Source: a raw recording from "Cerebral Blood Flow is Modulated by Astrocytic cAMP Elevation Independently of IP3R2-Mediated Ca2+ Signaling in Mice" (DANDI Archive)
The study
The authors ask whether raising cAMP in mouse cortical astrocytes changes vessel diameter, and whether that needs calcium release through IP3R2. Astrocytes express bPAC, a bacterial enzyme that makes cAMP under blue light, delivered by AAV.

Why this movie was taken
One of many recordings comparing IP3R2 knockout and control mice; not chosen for what it shows, and may be uneventful. Awake male knockout, 15 weeks, somatosensory cortex from above, one-photon macroscope. Left: albumin-mScarlet in blood plasma (surface vessels bright). Right: smoothed change from the first 14 s, -5% black to +5% white, mid-grey none. Bright lines along both walls mean widening, dark lines narrowing, one of each movement. Blue light at 14.2 to 15.2 s; dimming of all vessels during it is light leak. Clip 0 to 89.4 s, 150 frames about 0.6 s apart, each averaging 3 raw frames; an excerpt of a longer recording. Small sideways shifts corrected; broad brightness changes divided out; slow, even brightening of all vessels can be background bleaching. Astrocytes, cAMP and calcium are not visible. Scale not recorded; view may be rotated or mirrored.

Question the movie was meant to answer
Does vessel diameter change after the light pulse in a mouse lacking IP3R2, and if so where, when and in which direction?

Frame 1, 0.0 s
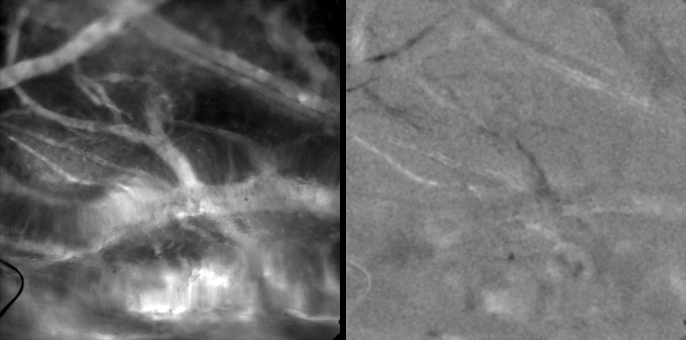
The pial vessels on the surface of the somatosensory cortex carry plasma labelled with albumin-mScarlet, so the signal marks the lumen and not the vessel wall. Arterioles set their calibre through smooth muscle tone, while the thinner-walled veins mostly follow pressure passively. Plasma label alone cannot separate the two, but the broad, diffuse trunk collecting a thick tributary across the middle is probably venous, and the slender, sharp-edged vessels beside it may be arterioles.

Beneath the surface, astrocytes wrap penetrating vessels with endfeet and can release vasoactive signals. IP3R2 is their main store-release channel for calcium, and this mouse lacks it. Blue light will drive bPAC to make cAMP in these unseen cells, testing whether cAMP alters vessel diameter without that route.

No light has been delivered yet, so this is resting tone in an awake animal. The vessels already depart slightly from their 14 s average: the large upper-left vessel has dark lines along both walls, the tributary has one along one side, and a slender vessel is slightly bright along its length. One frame cannot tell a calibre difference from an average shifted by changes elsewhere in those 14 s, so these offsets show only how the vessels start, not a dilation or constriction.

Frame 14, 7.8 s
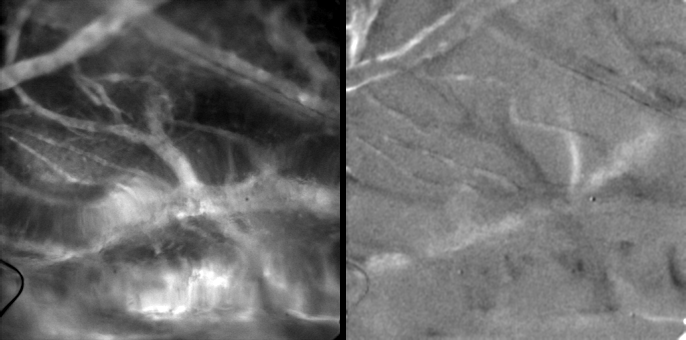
The cortical vessels change calibre on their own before any light arrives, so bPAC cannot be the cause. The large vessel crossing the far upper-left corner is steady for seven seconds, then widens by about 8% within 0.6 s, both walls turning from dark to bright between 7.2 and 7.8 s. The 14 s average includes this widening, so the earlier dark lines mark its resting calibre, not a narrowing.

At the same moment a short branch joining the central trunk brightens across its width, and so do two diffuse bands in line with each other on either side of the trunk, probably a deeper vessel crossing beneath it. These had been darker at 2.4 s and around 6.6 s, so their signal varies at rest too. The large vessel on the opposite upper side shows faint dark lines, so the change is not uniform.

In awake mice, body movement and arousal alter arteriolar tone and venous filling, and that is my guess here, with behaviour unseen. A 0.6 s rise is fast for relaxing smooth muscle and suits a pressure surge distending a thin wall, or tissue moving in depth. Only later frames can show whether the widening lasts.

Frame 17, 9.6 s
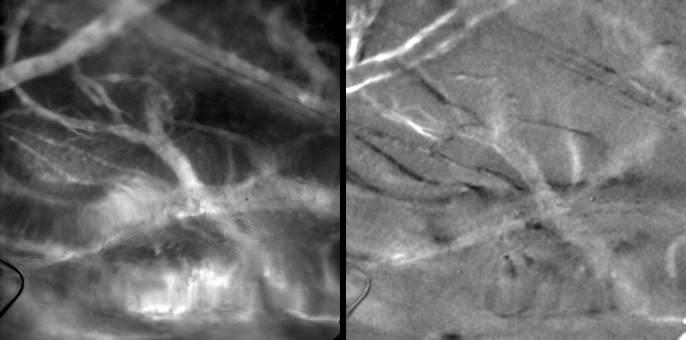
The vessels are still fluctuating on their own before the light pulse, and they no longer move together. The large upper-left vessel keeps both walls bright, more strongly by 9.0 to 9.6 s, so its widening has outlasted a single heartbeat or jolt. The thick tributary follows: one wall brightens at 8.4 s, both by 9.0 s, and the lumen between them by 9.6 s, which fits filling with more plasma.

Several slender vessels beside it do the reverse, faintly bright at 8.4 s, then mostly dark along their length by 9.6 s. If these are arterioles, their smooth muscle may be tightening while probable veins fill, as arousal or movement could cause. However, much of the darkening appears within 0.6 s, alongside new dark patches in neighbouring tissue, so a shift in depth could blur thin vessels without any constriction. The upper-left widening is the firmer finding, and it shows that lasting calibre changes here need no light.

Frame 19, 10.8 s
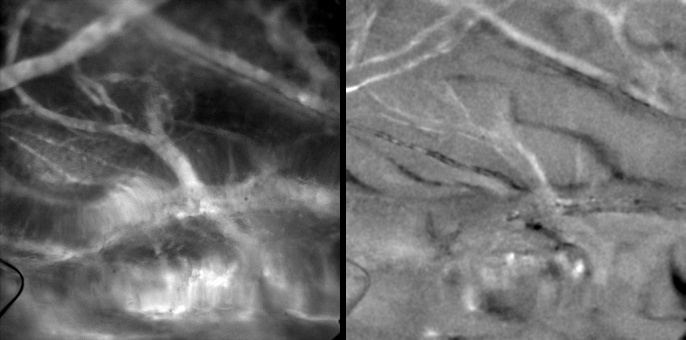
The upper-left vessel is already returning toward rest, while a different vessel begins to narrow. The large opposite vessel is really two in parallel: a broad one and a slim companion along its near side. By 10.8 s the companion is dark along its length and more than a tenth narrower than in the first seven seconds, while the broad vessel brightens along its far side. Narrowing in one and extra plasma in the other fits this pair better than a sideways slide. If the companion is an arteriole, its smooth muscle is probably tightening; the slender vessel beside the tributary narrows similarly.

The tributary stays about 5% wider than at rest. Its surroundings also shift by roughly half a pixel, and paired bright and dark patches appear beneath the central trunk from 10.2 s, so the tissue is deforming unevenly, which a whole-image shift correction cannot remove. The awake animal probably moved.

The upper-left vessel keeps both walls bright, but its widening has halved since 9.0 s. A curving vessel beside the tributary turns dark, which could be less plasma, constriction or defocus. bPAC has still received no light.

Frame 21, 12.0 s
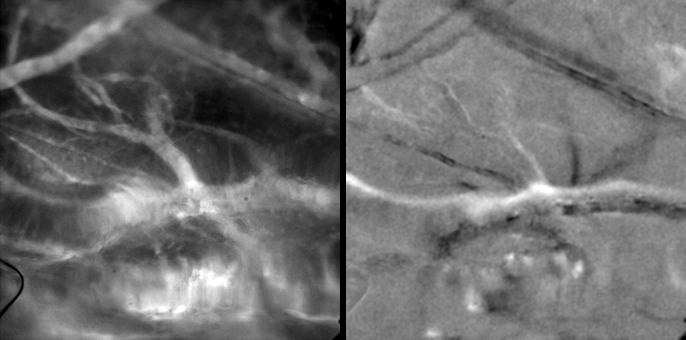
The widening of the large upper-left vessel has ended: its calibre is back at the value of the first seven seconds by 12.0 s, so it was a spontaneous swing of about four seconds. Its faint dark walls mark this return and not a narrowing, because the 14 s average includes the swing. The slim companion of the opposite vessel, in contrast, has truly narrowed by about a fifth, and the slender vessel beside the tributary by nearly as much.

The central trunk does something different. Plasma signal rises at its far left end at 11.4 s and by 12.0 s runs along its whole tributary-side margin. That order, end first and then along the vessel, fits a plasma-rich stream carried by flow. The stream stays on one side, as unmixed blood from one feeding branch would. Red cells are dark against labelled plasma (PMC9191662), so a cell-poor stream brightens a vessel without widening it. The opposite margin was already dark before the surge, so sliding does not explain the pair well.

The curving vessel beside the tributary loses its dark line within about a second, while a short branch near it turns dark, again more like changing plasma content or focus than muscle tone. All this precedes the light.

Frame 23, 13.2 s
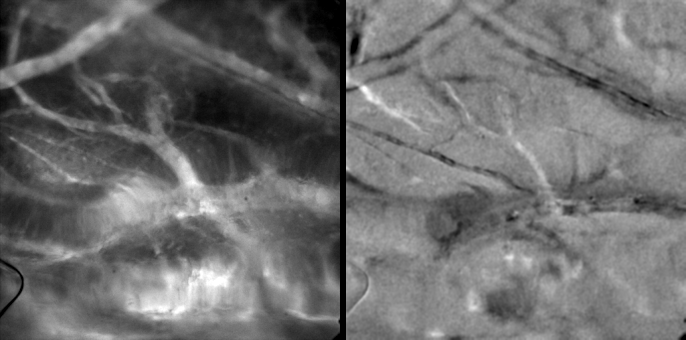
The plasma-rich surge leaves the probable venous trunk, fading first at its far left end by 12.6 s and last downstream of the tributary, which supports a stream moving along the vessel. The trunk's margins then turn dark by 13.2 s, the far one having been dark since before the surge, so the trunk carries less plasma signal or has moved in depth.

The slender branch upstream of the tributary is bright at 12.6 to 13.2 s without widening, as if it too fills with plasma-rich blood. The tributary itself remains about 4% wider than in the first seven seconds.

The slim companion of the large opposite vessel narrows further, to about a quarter below rest by 13.8 s, and the slender vessel beside the tributary is about a fifth narrower. In the companion both edges move inward while the signal falls, which fits narrowing better than defocus. If these are arterioles, their muscle is contracting, perhaps with arousal. The large upper-left vessel is simply at its resting calibre. With the light about a second away, some vessels start below rest and one above it, so later changes could be mere recovery.

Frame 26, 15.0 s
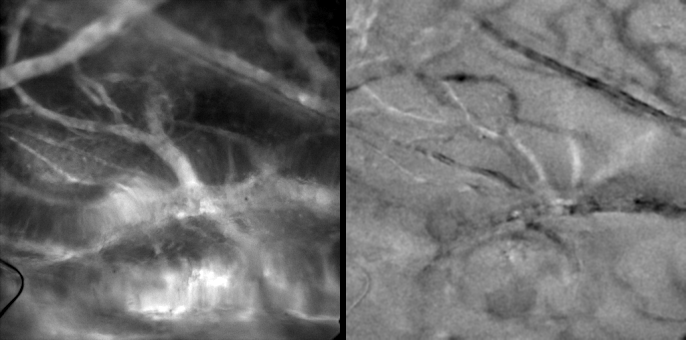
The cortical vessels keep shifting second by second as the blue light arrives. In the broad opposite vessel a bright band fills the far side by 13.8 s, before the light, peaks at 14.4 s and is gone by 15.0 s, as a passing plasma-rich stream would be. The slim companion along its near side stays about a quarter narrower than at rest throughout.

By 15.0 s, during illumination, two faint vessels joining the trunk brighten across their width, while a slender curving branch darkens. Whole-width changes suggest plasma content or focus more than calibre. The upper-left vessel loses its dark lines and is about 4% wider than at rest, so a second widening is beginning.

Its start coincides with the light, 0.8 s after onset. In other work, exciting astrocytes with channelrhodopsin raised cortical flow in anaesthetised mice after about 0.7 s (PMC4468581), so timing alone cannot rule out a response. But the same vessel made a larger jump before the light, together with the same faint vessels, so a repeat of that spontaneous event is likelier than an effect of bPAC.

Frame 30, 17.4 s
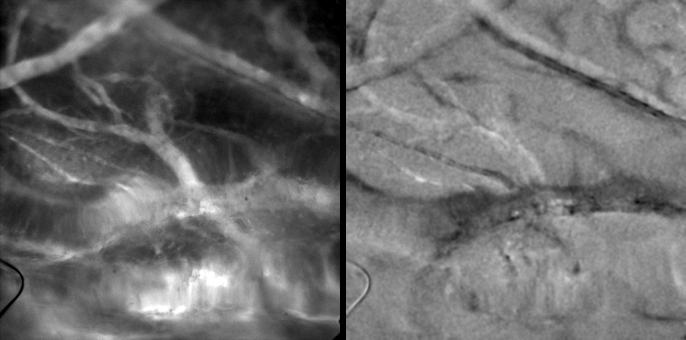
In the two seconds after the light, the cortical vessels show more short swings but no sustained widening. The large upper-left vessel widens again, to about 12% above rest at 15.6 to 16.2 s with both walls bright, and is nearly back by 17.4 s. It made a similar, larger swing of about 18% before the light, so bPAC is not needed to explain this one.

The slender curving vessel darkens along more of its length at 15.6 s while the two faint vessels beside it brighten; all three fade nearly together by 17.4 s. The same faint vessels brightened with the first swing, so one recurring event, probably movement or a pressure surge, could drive both. The broad opposite vessel's bright band returns around 16.8 s, then weakens, so its plasma-rich streams recur.

The slim companion is still over a fifth narrower than at rest, but its narrowing began before the light and stops deepening at about 16.2 s. In the trunk, darkness spreads along its tributary-side margin through 17.4 s. Because its edges are diffuse and were dark earlier, less plasma, narrowing or defocus all remain possible.

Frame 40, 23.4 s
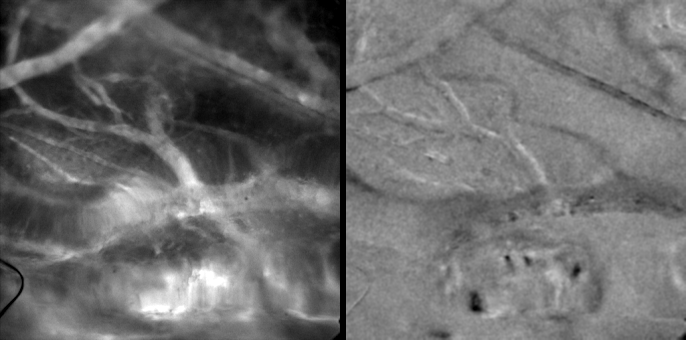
The vessels that narrowed before the light are now slowly reopening. The slim companion of the large opposite vessel is about a fifth below rest at 17 to 20 s and less so by 23.4 s, and the slender vessel beside the tributary loses its darkness from 20.4 s, regaining its resting calibre along much of its length. If smooth muscle tone caused these dips, it is relaxing; recovery from a bout of movement or arousal would look the same. The trunk's darkness is deepest around 17.4 to 18.6 s and thins steadily through 23.4 s, on a similar course.

The large upper-left vessel does not narrow: its dark edges at 18.6 to 19.2 s come from a small shift to one side, and its calibre stays within about 2% of rest.

The curving vessel darkens at 19.2 s, recovers, and darkens again by 22.2 s, so it is still fluctuating. The tributary and its slender branch stay bright, with the stem still 3 to 4% wider than in the first seven seconds, an excess that began before the light. Six to nine seconds after bPAC activation, no distinct diameter response stands out.

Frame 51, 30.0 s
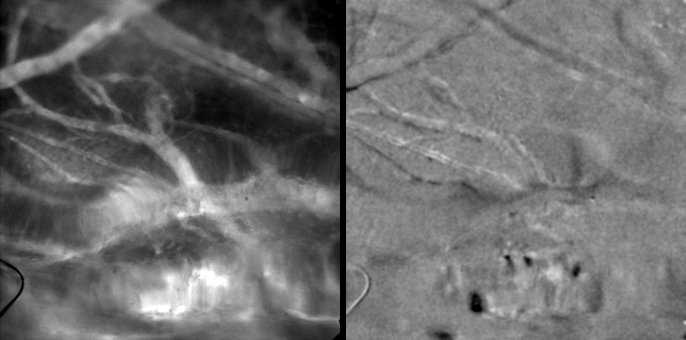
The thick tributary keeps the slight widening it gained before the light. Its bright line splits into paired bright walls by 25.8 to 26.4 s, but its stem is still only 3 to 4% wider than in the first seven seconds, as it has been since 8.4 s. This is therefore not a new dilation following bPAC activation.

The slim companion of the opposite vessel is now close to its resting calibre, completing a slow recovery from the narrowing that preceded the light. The large upper-left vessel also stays within about 2% of its own resting calibre; its dark walls at 25.8 to 27.6 s reflect an average that includes its earlier widening.

The slender vessel beside the tributary is the one candidate for a late dilation. It brightens along both walls by 28.8 to 30.0 s, and the half farther from the trunk is nearly a tenth wider than in the first seven seconds, the near half hardly at all. It had been a fifth narrower, so this could be overshoot after relaxation. Its neighbour darkens without narrowing measurably, as if losing plasma or focus. A short vessel joining the trunk darkens, recovers and darkens again, more like spontaneous fluctuation or motion.

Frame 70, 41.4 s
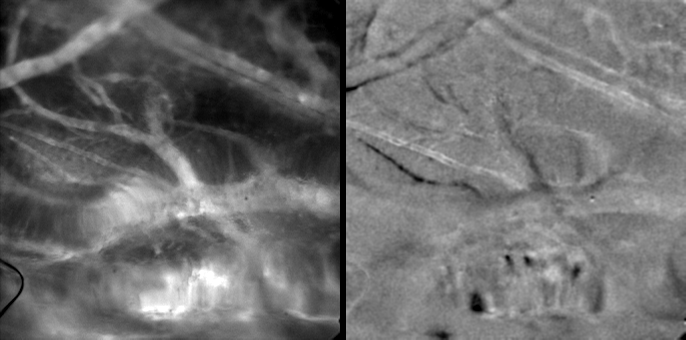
The tributary's extra width is draining away slowly. Its paired bright walls fade from 31.8 s and its lower stem is dark by 37.8 to 41.4 s, although the stem is still 2 to 3% wider than in the first seven seconds. The darkness therefore reflects less plasma signal more than constriction.

The slender vessel beside the tributary holds paired bright walls throughout. Its half farther from the trunk is 11 to 13% wider than in the first seven seconds, its near half only about 3%. Its neighbour deepens to a dark, beaded line from 33.6 s, losing signal without losing measurable width, so fewer plasma gaps or defocus is likelier than narrowing.

The large upper-left vessel is at its resting calibre, despite dark walls set against an average inflated by its earlier widening. The slim companion of the opposite vessel has fully recovered, which explains the bright band along the near side.

Most vessels have thus returned to where they began. At 16 to 26 s after the light, the slender vessel's widening is the only lasting change that a late cAMP effect could explain, but it is partial, about half a pixel, and follows a narrowing that preceded the light.

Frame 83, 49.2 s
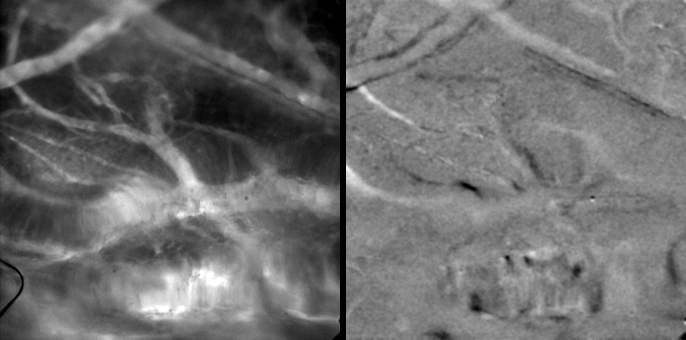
A new event begins in the cortical vessels, 33 s after the light and resembling the one before it. The mixed pattern holds until about 46.8 s. Then the slim companion of the large opposite vessel narrows from its resting calibre to nearly a fifth below by 49.2 s, and the slender vessel beside the tributary loses its extra width and falls about a tenth below rest. Two separate vessels narrowing together suggests a shared drive, such as arousal acting on smooth muscle, or a movement.

Plasma-rich blood appears at the same time. At 48.6 s the slender branch upstream of the tributary brightens sharply along one segment without widening, as a cell-poor column would, and it is fading by 49.2 s. The broad opposite vessel gains a bright band and the trunk's far left end lights up. The trunk brightened from the same end before the light, so bPAC is not needed to explain this.

The large upper-left vessel takes no part: its calibre stays within 2% of the first seven seconds, so its persistent dark walls do not show raised muscle tone.

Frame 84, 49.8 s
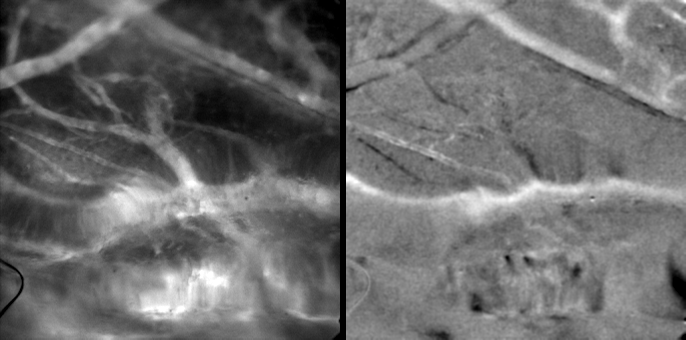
Plasma-rich blood now sweeps through the probable veins on the cortical surface. Within 0.6 s the brightening at the trunk's far left end spreads along its whole tributary-side margin, the band in the broad opposite vessel strengthens, and branches beyond that vessel brighten across their width. The trunk lit up in the same order at 11.4 to 12.0 s, before the light, so bPAC is not needed to explain it.

The spread from one end along the vessel fits flow. The tributary region hardly moves at this moment and no matching dark margin appears on the trunk, so sideways sliding is unlikely. The stream probably stays on one side because blood from one feeding branch has not mixed with the rest.

The slim companion is at its narrowest in this event, about a fifth below rest. Its narrowing began about a second before the surge, so a brief fall in inflow might send cell-poor blood into the veins; this order is seen, the link is a guess. The slender vessel beside the tributary regains its bright walls and its neighbour darkens again. The upper-left vessel is unchanged at its resting calibre.

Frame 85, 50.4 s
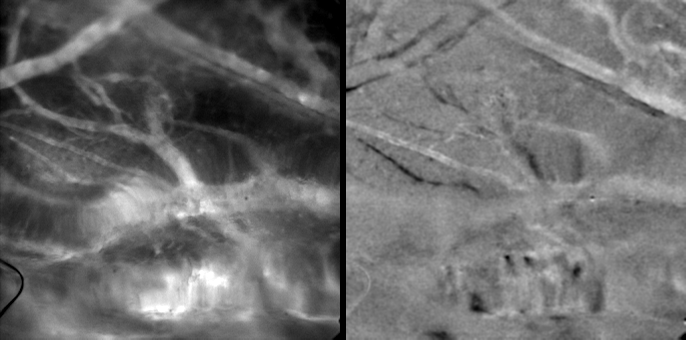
The plasma-rich surge in the probable veins is already passing. Within 0.6 s the trunk loses nearly all the brightness along its tributary-side margin, keeping a little downstream of the tributary, where the surge would arrive last. The band in the broad opposite vessel weakens too. Transit this quick fits blood flowing through, and it is not a lasting change in calibre.

The slim companion beside that vessel stays nearly a fifth narrower than at rest, so its narrowing outlasts the surge. The slender vessel near the tributary has instead recovered most of its extra width, so the two no longer move together.

The faint curved vessel joining the trunk brightens, with a dark band along its inner side, which suggests a small shift as well as more plasma. The tributary keeps one dark wall, so it shows no symmetric narrowing. The slender vessel's neighbour darkens over a longer stretch toward the trunk, probably through plasma content or focus, because its width does not fall. The large upper-left vessel remains at its resting calibre. None of this points specifically to cAMP.

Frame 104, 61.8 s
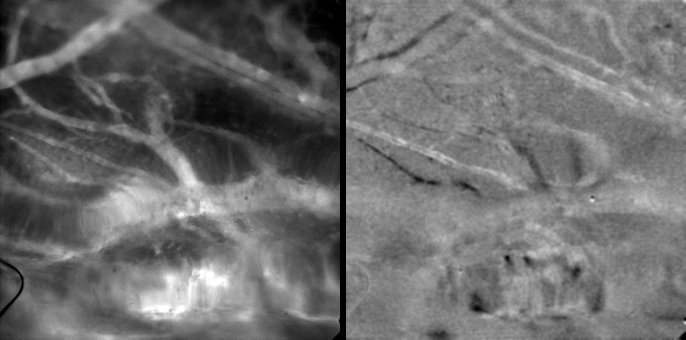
The probable veins surge again, which makes a recurring event likelier than a bPAC response. At 53.4 to 54.0 s the trunk brightens from its far left end along its tributary-side margin, brightest downstream at 54.6 s, and the broad opposite vessel refills; both have faded by 56.4 s. The order again fits plasma-rich blood carried along the trunk.

The slim companion narrows to about 13% below rest in this event, and the slender vessel beside the tributary loses its extra width while its dark neighbour regains signal. By 61.8 s all three have reversed: the companion is back at its resting calibre, the slender vessel's far half is about a tenth wider than in the first seven seconds, and its neighbour is dark again. Tone that tightens and relaxes with arousal could do this in the first two, though tissue movement may contribute.

The recovered companion, with its two walls, accounts for the finely doubled bright lines along the near side of the opposite vessel at 58.2 to 61.8 s, so they do not show a new dilation. The large upper-left vessel stays within about 2% of its resting calibre 46 s after the light.

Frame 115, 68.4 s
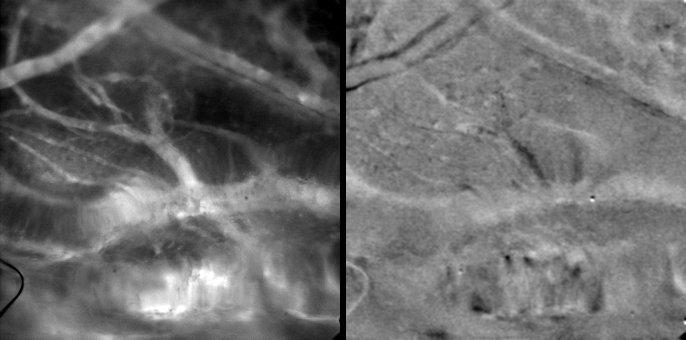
The slim companion of the large opposite vessel is narrowing again. Its near-side lines fade by 64.8 s and it is dark by 68.4 s, about a tenth below its resting calibre, while the broad vessel beside it stays bright along its far side. This pairing reflects two vessels, one narrowing and one carrying more plasma, and not one vessel sliding sideways.

The slender vessel beside the tributary follows: its extra width shrinks from about 64 s, partly recovers at 66.0 s, and by 68.4 s is replaced by a slight narrowing. Its dark neighbour brightens over the same interval. Shared timing across separate vessels fits a common drive, either arousal acting on smooth muscle or movement of the tissue. The trunk's far left end and tributary-side margin brighten from 67.8 to 68.4 s, resembling the start of the earlier plasma surges.

The large upper-left vessel is at most 2 to 3% narrower than in the first seven seconds, 53 s after the light, which is close to its own scatter. Its dark walls mostly reflect an average raised by its widening before the light, so they are no evidence of raised muscle tone or of a cAMP effect.

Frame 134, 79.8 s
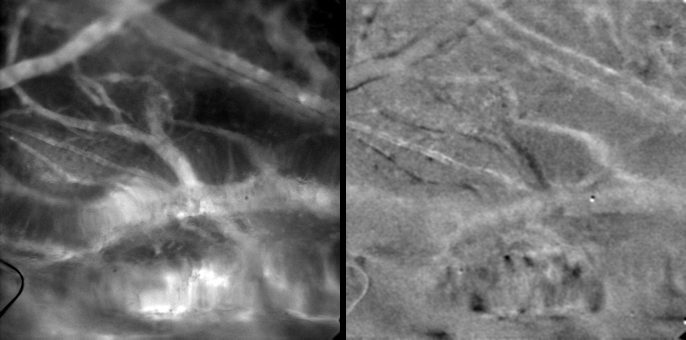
Plasma-rich surges keep passing through the probable veins, in the trunk at 69.0 to 69.6 s and again at about 72.6 to 73.8 s, each fading within a couple of seconds. The slim companion of the opposite vessel, still narrow at 69.0 s, reopens to near its resting calibre by 79.8 s, which restores the bright lines on both sides there from 76.2 s. The slender vessel beside the tributary recovers its widening of almost a tenth along its far half. These repeated narrowings with full recovery look like spontaneous fluctuation.

The large upper-left vessel makes only small swings, about 3% below its resting calibre at 72.0 s and 3 to 5% above it at 73.8 to 74.4 s. Its changing dark walls follow these, so no sustained narrowing is present.

The faint curved vessel joining the trunk brightens, fades at 74.4 s, then brightens along its whole width by 79.8 s, gaining signal with little change in width. That suits more plasma, or a move into focus. The tributary keeps one dark wall but its stem has the width of the first seven seconds. About 65 s after the pulse, no consistent cAMP effect stands out.

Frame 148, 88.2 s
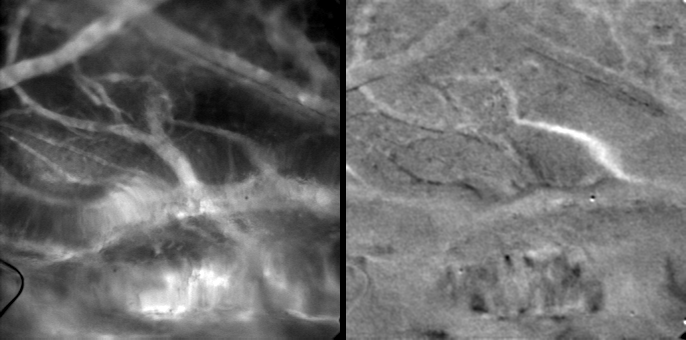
A column of plasma-rich blood moves through the faint curved vessel toward the trunk, the strongest local change so far. The vessel fades from 79.8 to 85.2 s and partly recovers by 87.0 s. At 87.6 s it lights up along its whole course, strongest in the slender branch near the tributary's head. By 88.2 s that upstream part is fading while the end near the trunk is brightest. The signal rises by about a quarter with no widening and no matching dark edge, so it fits a cell-poor column carried by flow better than swelling or sliding. Flow toward the trunk supports calling this vessel a vein.

Other vessels change too. The slim companion of the opposite vessel narrows by about 14% at 84.6 to 85.8 s, reopens, and narrows again by 88.2 s; the slender vessel beside the tributary loses its extra width at the same two moments. The broad opposite vessel carries a bright stream at 85.8 to 86.4 s. The upper-left vessel stays within about 2% of rest. This is the recurring combination of brief narrowing and plasma-rich streams seen before the light, so at 73 s after the pulse it is not evidence of a bPAC response.

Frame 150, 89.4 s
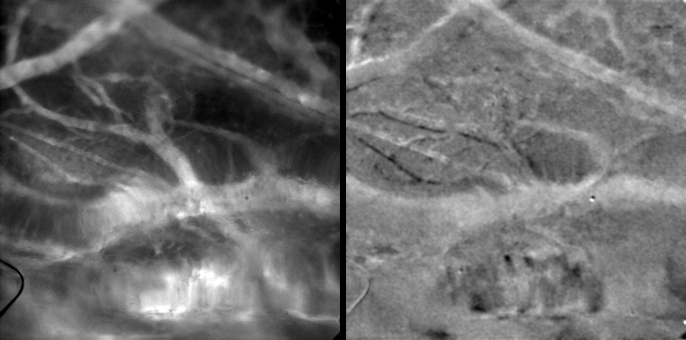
The plasma-rich column leaves the faint curved vessel within 0.6 s, as expected if it was carried on into the trunk. Its weaker return at 89.4 s bends toward the trunk's near margin, suggesting some displacement as well.

The probable veins meanwhile surge again: the trunk brightens from its far left end by 88.8 s and along its whole length by 89.4 s, when the broad opposite vessel also brightens across its width. This resembles the surge before the light, so recurring plasma-rich streams, perhaps set off by movement or arousal, remain my guess.

The slim companion is still slightly narrowed. The slender bright vessel is wider again and its neighbour dark. The upper-left vessel begins to widen, about 5% above its resting calibre, and the clip ends before showing whether a swing like the first two follows.

Through 74 s after the pulse, this knockout shows no consistent diameter response. Most vessels return to the calibre of the first seven seconds, and only one slender vessel is repeatedly wider, along part of its length. One noisy recording cannot exclude a small response or settle IP3R2's role.

